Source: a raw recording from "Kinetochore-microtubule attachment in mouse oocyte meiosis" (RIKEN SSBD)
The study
The authors ask how the stability of attachments between kinetochores and microtubules is controlled in space and time during meiosis I in mouse oocytes, examining Aurora B/C kinases, Cdk1, BubR1 and the phosphatase PP2A.

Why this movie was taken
It is one of a collection of recordings of different PP2A regulatory subunits (B55, B56, PR72), each fused to three mEGFPs, apparently so that their distributions can be compared. This oocyte expresses B55, identified by the folder name. Left panel: fluorescence, green for the B55 fusion and magenta for H2B-mCherry (chromosomes), a maximum projection of 17 confocal planes 1.5 µm apart, so depth is lost. Right panel: transmitted light, middle plane only. There are 57 frames about 15 min apart, from 0 to 839.2 min; field 30 µm, 0.068 µm per pixel. Two frames are missing and black. The stage at the first frame, the mouse strain and any treatment are not recorded. Whole-field jumps are probably microscope re-centring. Images are smoothed, gamma 0.8, with fixed contrast per channel for this movie, so weak signal may be mostly background; bleaching is uncorrected.

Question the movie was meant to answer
Where is the B55 fusion relative to the chromosomes as meiosis proceeds, and does its distribution change over time?

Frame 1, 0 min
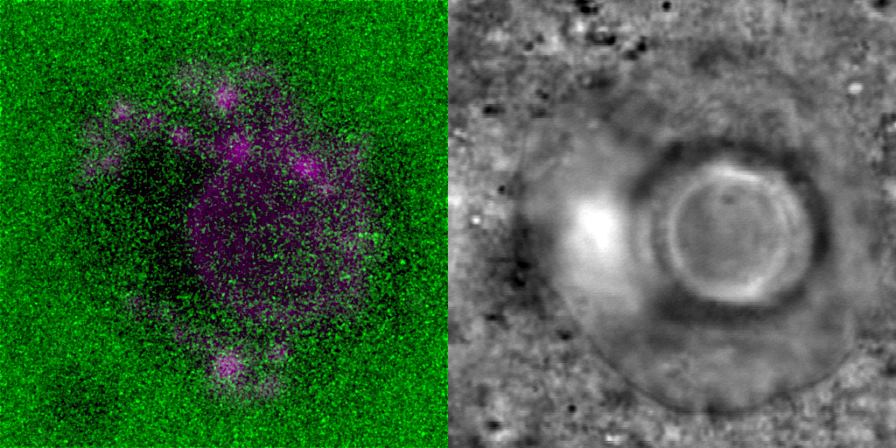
This is a mouse oocyte still in prophase I arrest, or at most on the verge of leaving it. Its nucleus, the germinal vesicle, is intact: a smooth boundary separates clear nucleoplasm from granular cytoplasm and encloses a large, round nucleolus with a small vacuole-like spot. H2B-mCherry marks several separate chromatin clumps toward the nuclear periphery and beside the nucleolus, plus a weak haze over the nucleolus. The projection cannot show whether that haze lies within the nucleolus or around it, and no individual bivalents are resolved.

When Cdk1 activity rises, an oocyte normally breaks down the nuclear envelope, condenses its bivalents, builds a spindle without centrioles, and over several hours attaches kinetochores to microtubules before segregating homologues. Aurora B/C phosphorylation destabilises those attachments, and PP2A can oppose it. PP2A's regulatory subunits help determine where it acts and on which substrates; in other cells, B56 is the subunit recruited to kinetochores through BubR1, whereas B55 is linked mainly to reversing Cdk1 phosphorylation.

Here the B55 fusion fills the cytoplasm and is much weaker over the nucleus, with no enrichment on chromatin. The envelope probably keeps it out, so the test is whether B55 reaches or concentrates on chromosomes once that barrier goes.

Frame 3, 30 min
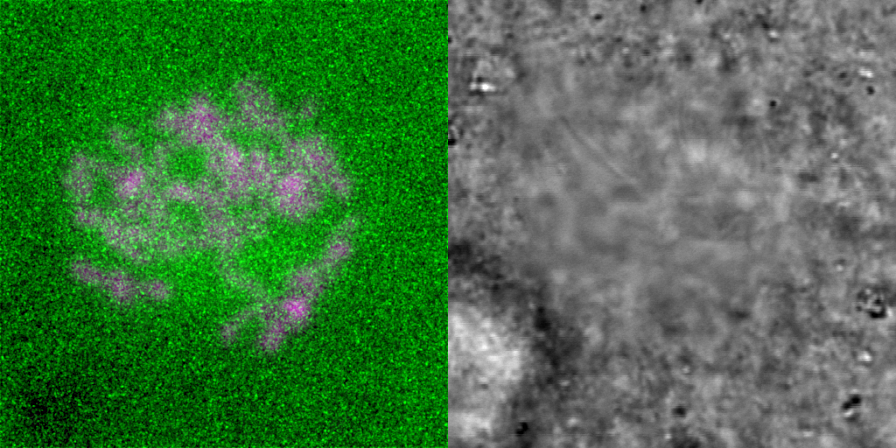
The oocyte has resumed meiosis and broken down its germinal vesicle. At 15 min the envelope and nucleolus were still intact, so breakdown took place within a single 15 min interval. Now both are gone, leaving a smooth, organelle-poor zone that grades into granular cytoplasm. This speed fits the switch-like rise in Cdk1 activity known to disassemble lamins, pores and nucleoli, although Cdk1 is not measured here.

The H2B haze over the nucleolus vanished along with it, so that pool was probably nucleolus-associated and has dispersed. The chromatin now forms a loose cluster of irregular, elongated masses across much of the former nuclear space, consistent with condensation under way, but no bivalents can be counted.

B55 has flooded in, which supports the barrier explanation. It looks slightly stronger between the chromosomes than in the surrounding cytoplasm, perhaps because few organelles occupy that space, though selective retention is possible. The chromosomes themselves show no clear B55 foci.

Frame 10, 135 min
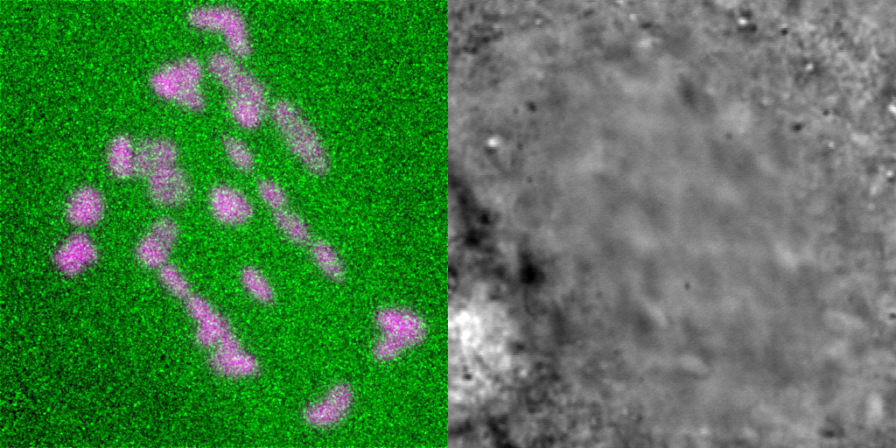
The oocyte has finished condensing its chromosomes and entered prometaphase, spreading them without yet gathering them at an equator. By 60 min the tangled masses of 30 min have become compact, separate bodies, mostly bivalents, around a chromosome-poor centre. By 90 min they extend along one diagonal axis, growing from roughly 20 µm across to nearly the full field; afterwards they mainly change places and tilt.

Many bivalents lie with their long axes near this diagonal, which suggests microtubules are pulling or sliding them along a growing acentrosomal array. The spindle is unlabelled, so this is a guess. Unstable attachments, as Aurora B/C activity is known to maintain early on, would permit such rearrangement. The organelle-poor zone has also widened, so organelles are being pushed or kept out.

B55 remains diffuse, mildly stronger in this zone than in granular cytoplasm, with no foci or coating on the condensed chromosomes. Removing the envelope therefore gave B55 access without detectable chromosome recruitment.

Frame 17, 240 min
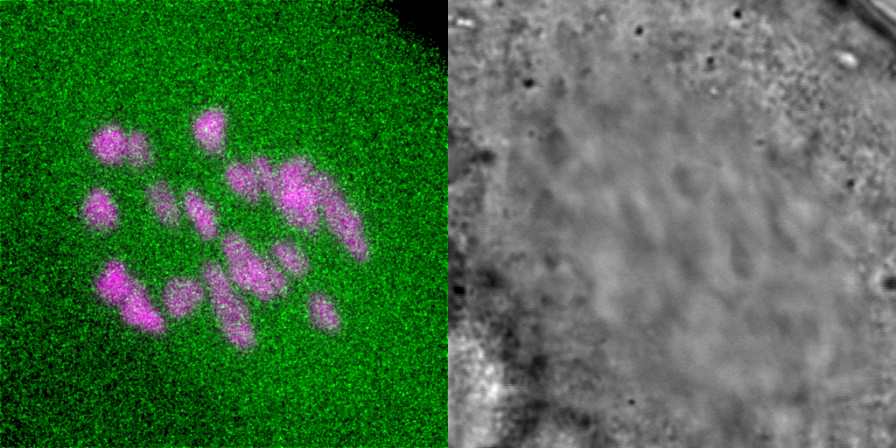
The oocyte has begun congression: its bivalents are drawing in toward a broad equatorial band but have not formed a tight plate. The gathering comes in steps rather than one sweep. Along its former long diagonal the set shortens from about 25 µm at 150 min to about 18 µm at 180 min, spreads back to about 22 µm at 195 min, reaches its tightest, about 15 to 16 µm, at 210 to 225 min, and has loosened again to about 19 µm by 240 min. Bivalents are therefore still being gained and lost from the band. Many still point along that diagonal while spread across it, which strengthens the guess that it is the axis of an unlabelled, increasingly bipolar spindle. Opposing pulls and chromosome-arm motors could produce this, but attachment stability is not visible here.

The oocyte edge comes into view, but re-centring prevents calling this migration toward the cortex.

B55 stays diffuse and strongest around the chromosomes, falling off toward organelle-rich cytoplasm. The overall signal is dimmer, possibly through bleaching. No chromosomal foci appear, so congression proceeds without detectable B55 recruitment.

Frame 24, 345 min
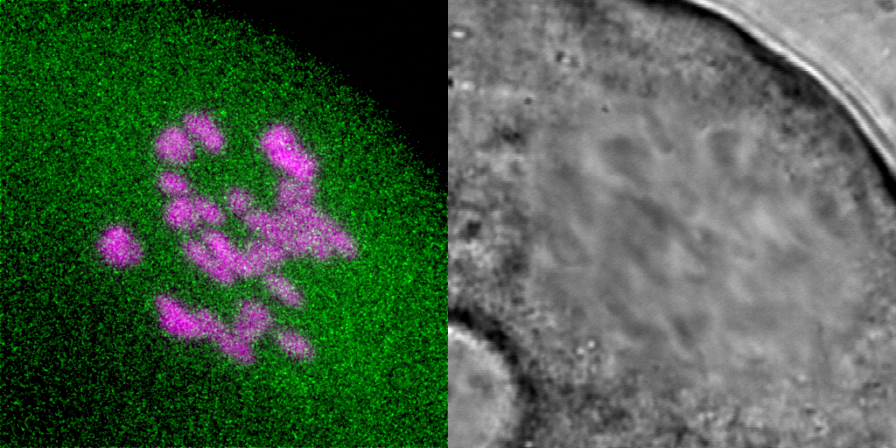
The oocyte is still in prometaphase: congression partly slips back before resuming, and no stable plate forms. Between 240 and 300 min the bivalents spread again along the presumed spindle axis, one lying well beyond the rest at one end. By 345 min that end has drawn in and the group is its most compact yet, though one bivalent remains apart on the flank. Such back-and-forth probably reflects attachments still being made, released and corrected, as is known for mouse meiosis I, but kinetochores are not visible here.

Faint transmitted-light streaks in the organelle-poor zone now parallel many of the elongated bivalents, strengthening the spindle guess. The chromosomes also lie nearer the cortex, with the gap down by roughly a third within the same fields. This may be early migration, with the axis roughly parallel to the surface, though rotation or focal drift could contribute.

B55 dims further but stays diffuse, with no chromosomal foci, so congression resumes without detectable recruitment.

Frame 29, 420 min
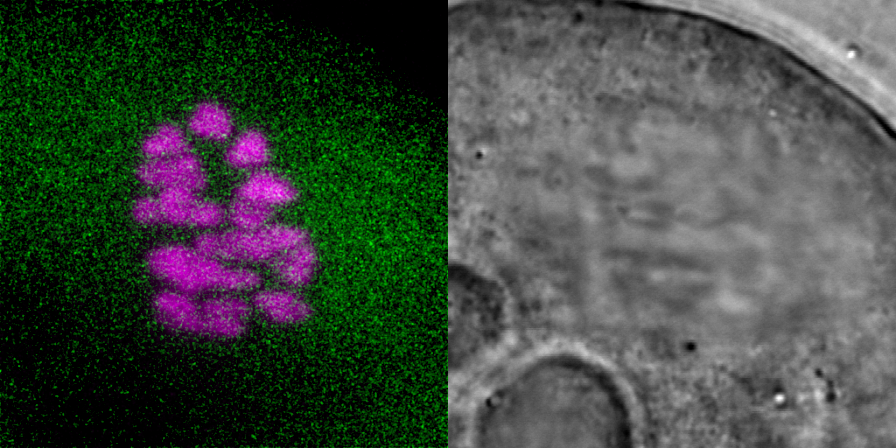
The oocyte has brought its bivalents into a broad equatorial band, its closest approach yet to metaphase I. The outlying bivalent drifts back toward the group by 375 min, and most of the tightening comes between 390 and 405 min, narrowing the set along the presumed spindle axis from about 17 µm at 345 min to about 12 µm. It holds through 420 min, with many bivalents elongated across the band. This probably reflects biorientation as attachments stabilise, consistent with falling Aurora B/C influence over kinetochores in other work, but kinetochores are not visible here.

The transmitted-light streaks have turned with the bivalents and still parallel them, further supporting the spindle guess. The axis now lies more obliquely to the cortex, but the chromosomes have not moved closer, so the earlier suggestion of migration is weakened.

B55 dims again, possibly through bleaching, and stays diffuse. Speckles over chromosomes resemble the surrounding noise, so alignment brings no detectable recruitment.

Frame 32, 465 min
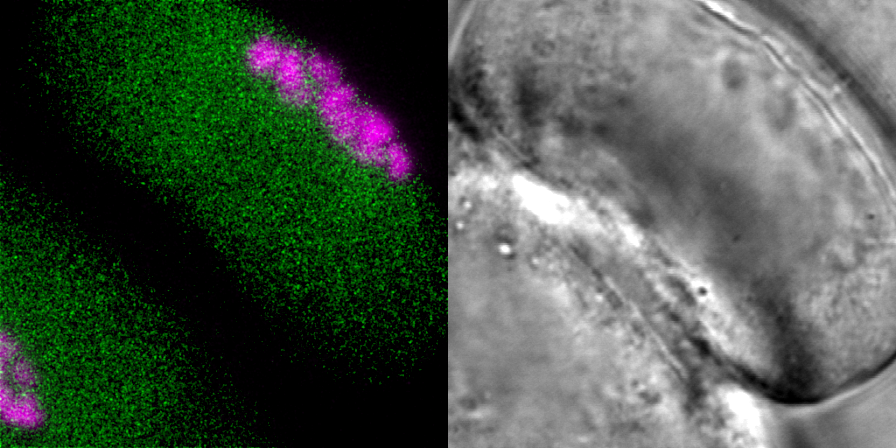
The oocyte has gone through anaphase I and is far into cytokinesis, with a set of chromosomes on each side of a deep cleft. At 435 min its bivalents were still together in a broad band, so segregation and most of the furrowing took place within 30 min, with no view of anaphase onset. The sets lie almost 30 µm apart; the one fully in view forms a bar close to the cortex, perpendicular to the division axis.

The spindle checkpoint has probably been satisfied, letting APC/C trigger loss of securin and cyclin B so that separase could cleave arm cohesin. The cortical product, probably the first polar body, is a flattened slab about 13 µm thick and about as long as the field. That looks large, but a newly pinched polar body in another oocyte of this dataset (expressing B56) has much the same shape before it rounds up. In other work, the mouse spindle keeps pushing into the cortex after anaphase onset and makes it protrude (PMC6168559). The field holds too little of either cell to judge how asymmetric the division is.

B55 is in both products and nearly absent from the cleft, still without chromosomal enrichment. If B55 helps reverse Cdk1 phosphorylation here, control is probably through its activity (Greatwall–ENSA in other systems) rather than relocation to chromosomes.

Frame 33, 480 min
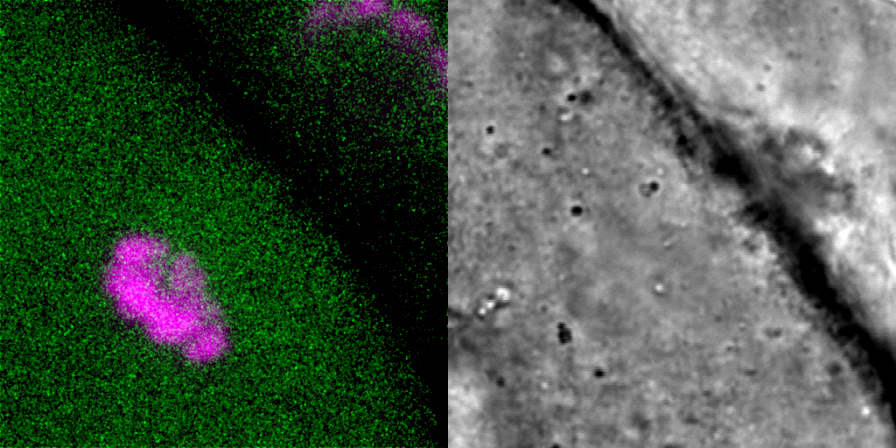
The oocyte has completed segregation and is probably late in polar body cytokinesis. The view has shifted to the sister set of chromosomes, so the jump itself is not movement. The cleft now runs across the whole field as a narrow, sharp boundary. The B55-poor gap between the products has shrunk from about 7 µm to 2 or 3 µm, and the two sets lie closer, roughly 23 µm apart instead of 28 µm, although both estimates involve a cropped set. This suggests that the two products have closed up against each other as the anaphase spindle shortened or relaxed, although a change of tilt or focal plane could contribute and no midbody is resolved.

The set in the sister cell, probably the retained oocyte, is a compact body about 10 µm long with a dimmer centre, like a tilted plate or ring. It still lies about 11 µm from the cleft. The chromosomes remain dense and no nuclear envelope is visible, consistent with the direct passage into meiosis II known in mouse oocytes.

B55 fills this cell without marking chromosomes. Its weaker signal in the other product is not clear evidence of unequal partitioning, because H2B dims there too, probably through depth.

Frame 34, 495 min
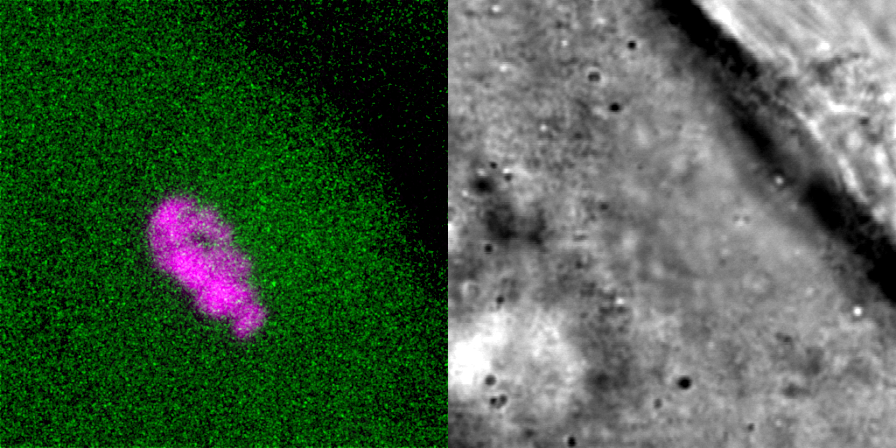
The retained oocyte is between the divisions, still holding its chromosomes condensed. They remain a compact set about 10 to 11 µm long, roughly parallel to the cleft and about 11 µm from it. The dim centre is now a clearer hole, supporting a ring-like arrangement, perhaps around spindle microtubules, although tilt or focus could sharpen it. Mouse oocytes normally pass through a short interkinesis of about 40 min with partial decondensation (PMC6680117). Here the set stays bright and tightly clumped with no nuclear envelope visible, so Cdk1 activity has probably been kept or restored enough to prevent interphase, but no meiosis II spindle can be identified.

The dark cleft is broader in places, and the neighbouring product's surface looks folded or streaked. Focus could account for this, and abscission cannot be judged. The other chromosome set has left view with the field shift.

B55 fills the retained cell, perhaps slightly stronger in the smooth, organelle-poor cytoplasm facing the cleft, with no chromosomal enrichment. Its signal over the field is about twice that at 435 min, so the earlier dimming cannot have been bleaching alone; imaging depth, or how much cytoplasm lies in view, must have contributed. Its near absence beyond the cleft may likewise reflect depth rather than loss.

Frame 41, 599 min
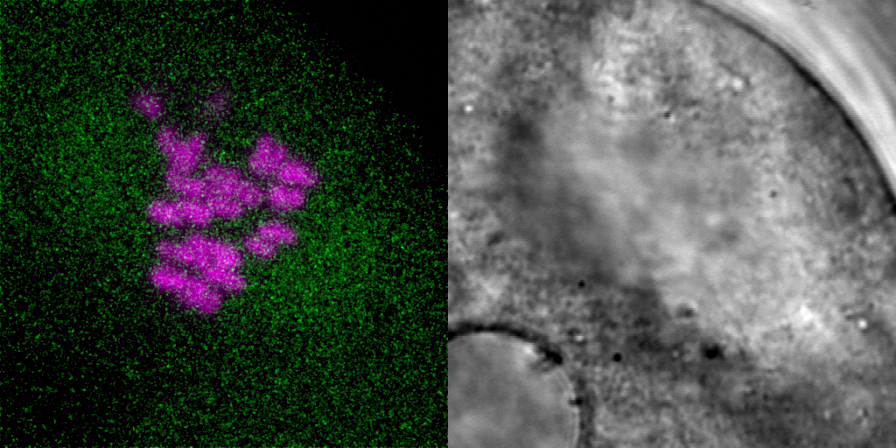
The oocyte has entered a prometaphase II-like state: its compact chromosome set has opened into separate condensed bodies without visibly passing through a nucleus. The set stays compact through 510 min, loosens from 524 to 539 min and is fully dispersed over about 15 µm by 569 min. It gathers somewhat at 584 min, but by 599 min has outliers again and no plate. Rebuilding of a spindle, with chromosomes making and losing attachments, could produce this. At 569 min about 17 bodies can be told apart, close to the 20 expected of one set, and their combined area is only about three quarters of that of the bivalents before division. In another B55 oocyte, whose second set stays visibly separate, the ratio is the same.

The cleft fades from 524 min, shrinks to a lateral wedge at 539 min and is lost by 584 min, when granular cytoplasm reaches a smooth outer cortex. Since the chromosomes look like a single set, the polar body has more probably rotated out of the focal plane than fused back. Furrow regression without mixing of the chromosomes cannot be excluded.

B55 now reaches this outer cortex, dimmer overall. From 569 min it forms two diffuse patches on opposite flanks of the chromosomes, roughly where spindle poles would lie, still without chromosomal foci.

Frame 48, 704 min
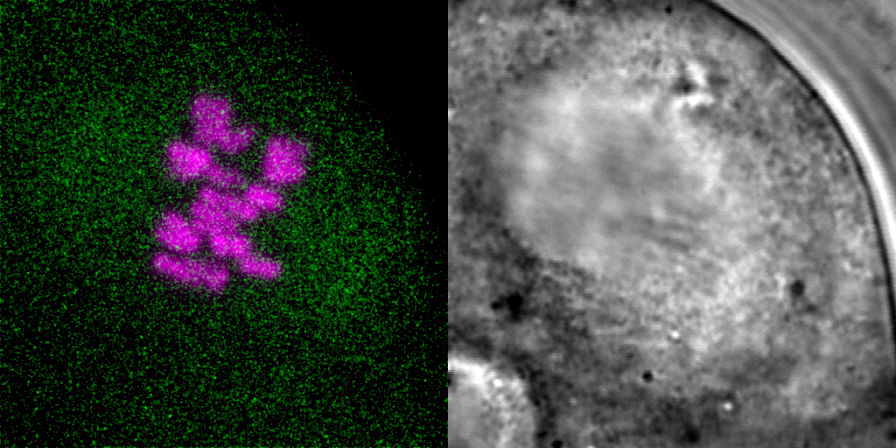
The oocyte has gathered its condensed chromosomes into a broad, plate-like band, consistent with late prometaphase on a rebuilt spindle. Congression is fast at first: by 614 min the set is compact. Two bodies set apart at 599 min were dimmer than the rest and are no longer seen separately; they may have joined the group or left the imaged depth. The set then rearranges at 629 min, and from 659 to 689 min many elongated chromosomes lie parallel, obliquely across the band. Streaks in the organelle-poor zone run the same way, as spindle fibres would. At 704 min the band is still loose, so attachments are probably still being corrected.

No sharp cleft has reappeared, but a blurred dark edge still borders the chromosome region, as an overlying or underlying polar body could cast. The chromosome area has stayed about the same since 569 min, so no second set has joined this spindle. The smooth, dark-rimmed sphere away from the cortex is not a product of the division, because similar spheres sat there long before it; it is probably an oil droplet left by injection.

B55 remains slightly stronger on the two flanks of the chromosomes, roughly toward the presumed poles. Discrete pole binding is not evident, nor is chromosomal recruitment.

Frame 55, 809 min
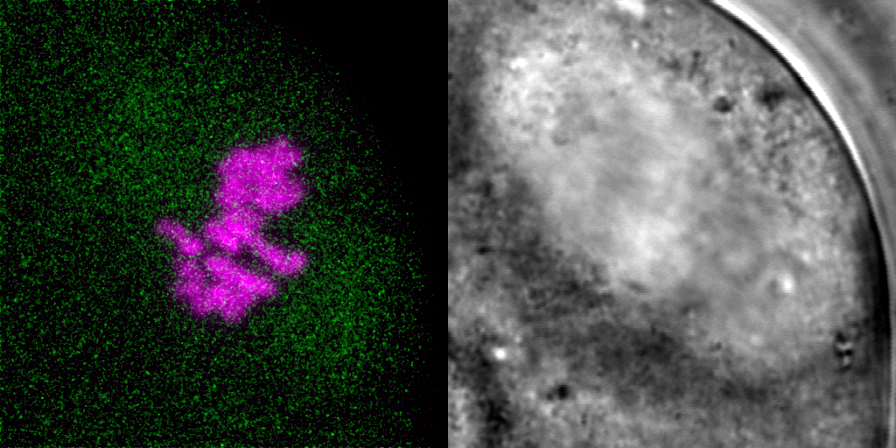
The oocyte holds its condensed chromosomes in a broad band without perfecting the plate or starting anaphase. The band is narrowest and most orderly around 734 to 749 min, with many chromosomes parallel across it. It then bunches into uneven clumps, and at 809 min it is still about 12 µm long with members projecting from both sides. Forces on the chromosomes are therefore roughly balanced but not settled. Mouse oocytes normally arrest at metaphase II because Emi2 restrains APC/C. The lack of segregation fits that, but a prolonged prometaphase with uncorrected attachments would look the same.

At 749 min alone, one faint H2B body appears about 9 µm to the side of the band. Much dimmer than the chromosomes, it probably lies at the edge of the imaged depth, as chromatin of the first polar body might, although a stray chromosome is possible.

The organelle-poor zone is now stretched along the chromosomes' long axes, oblique to the cortex, supporting a bipolar spindle on that axis. No sharp cleft has returned.

B55 keeps its weak, diffuse enrichment on both flanks of the band, following this axis as the band tilts. That persistence makes noise unlikely; B55 may associate loosely with spindle ends or simply fill organelle-poor cytoplasm. It still shows no chromosomal foci.

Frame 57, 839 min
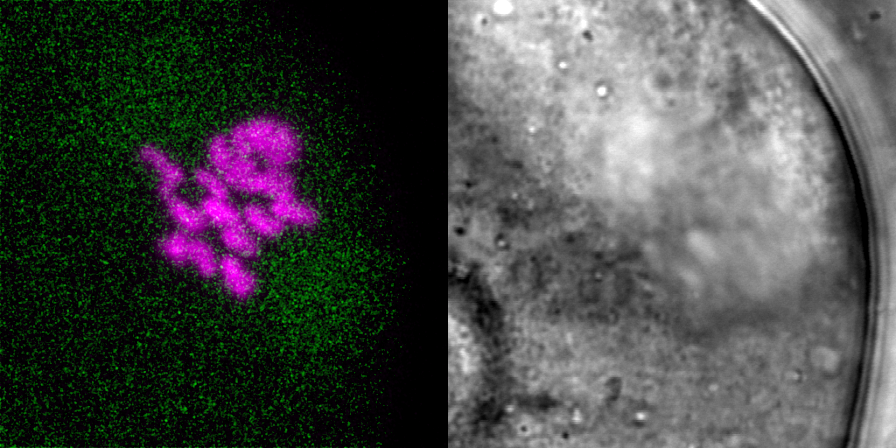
The oocyte ends the recording still condensed and undivided, with its chromosomes loosening rather than settling into a metaphase plate. By 824 min the clumps of 809 min have begun to separate, and by 839 min more individual bodies stand apart. The band is still about 11 to 12 µm long but has widened from about 8 to 10 µm, with one elongated chromosome projecting toward a presumed pole and one end opening around a small gap. No two sets move apart, so this is not anaphase; attachments are probably still turning over, although tilt in the projection could also open the band. Prometaphase II takes about 70 min in other mouse oocytes (PMC6680117), so a band still loose some five hours after the chromosomes individualised favours a prolonged prometaphase or an unstable plate over a settled metaphase II arrest. An excess of chromosomes is an unlikely cause, because the area they cover remains that of a single set. No sharp cleft has returned.

B55 remains on both flanks, now most evident as a diffuse patch on the cortical side, overlapping the organelle-poor zone. Across the movie, B55 goes from nuclear exclusion to diffuse access after envelope breakdown, later with weak enrichment flanking the chromosomes, but never with detectable chromosomal foci.

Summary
The oocyte begins in prophase I arrest, with its nuclear envelope keeping most B55 in the cytoplasm. The envelope breaks down between 15 and 30 min, presumably as Cdk1 activity rises, and B55 spreads around the condensing chromosomes. Separate bivalents spread by 90 to 135 min, gather in steps by 210 to 225 min, slip back until about 300 min, then form a broad band by 420 min. The spindle is unlabelled, but these movements fit microtubule attachments being made and corrected until enough are stable. Known checkpoint release and separase activation would then explain anaphase I, which occurs between 435 and 465 min alongside a deep furrow that cuts off a flattened product, probably the first polar body.

The retained chromosomes stay condensed, with no nucleus seen, and disperse again by 569 min. The cleft disappears between 524 and 584 min, probably because the polar body leaves the focal plane, although regression cannot be excluded. The chromosomes form a loose band by 704 min, are most orderly around 734 to 749 min, and loosen by 839 min without a second anaphase.

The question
The movie answers this partly. B55 distribution changes clearly at the large scale: it is largely excluded from the nucleus at 0 min and diffuse around chromosomes from 30 min (still so at 240 min). It fills both division products at 465 min, without chromosomal enrichment. From 569 min to the end it is weakly stronger on two opposite flanks of the chromosomes, near the presumed spindle ends; there are hints of this from about 345 min, but shading by a droplet and the fall-off at the cortex confuse them. No frame shows convincing chromosomal or kinetochore foci. In a B56 recording of the same dataset, foci on the bivalents stand out from about 255 min, so recruitment of that strength should have been visible here. Weaker or brief recruitment cannot be excluded, because the signal is dim, projected, sampled every 15 min and without a kinetochore marker, and phosphatase activity is not shown.

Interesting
1. After the cleft is lost, the chromosomes still look like one set. About 17 bodies are separable at 569 min, and their area is about three quarters of the bivalents' area, as in another B55 oocyte whose second set stays apart. I am fairly sure the two sets did not merge, less sure where the polar body went. Faint H2B bodies at 599 and 749 min may be its chromatin at the edge of the imaged depth. Whole-oocyte 3D imaging with a membrane marker, followed by chromosome counts, would test it.

2. B55 persists beside the chromosomes, following their axis as it tilts. Another B55 oocyte shows the same flanking patches, more clearly. It could bind spindle ends loosely or simply fill organelle-poor cytoplasm. The pattern is fairly secure, its cause is not. Compare B55 with free 3mEGFP and a tubulin label, with and without nocodazole.

3. B55 signal rises until about 120 min, falls about fourfold by 435 min, roughly doubles again by 495 min, then declines to the end. Bleaching alone cannot produce the rebound, which coincides with the division and the move to a new view. Depth and shading probably explain much of the fall, with bleaching and protein turnover possible contributors. Reduced-exposure controls and timed immunoblots would separate them.

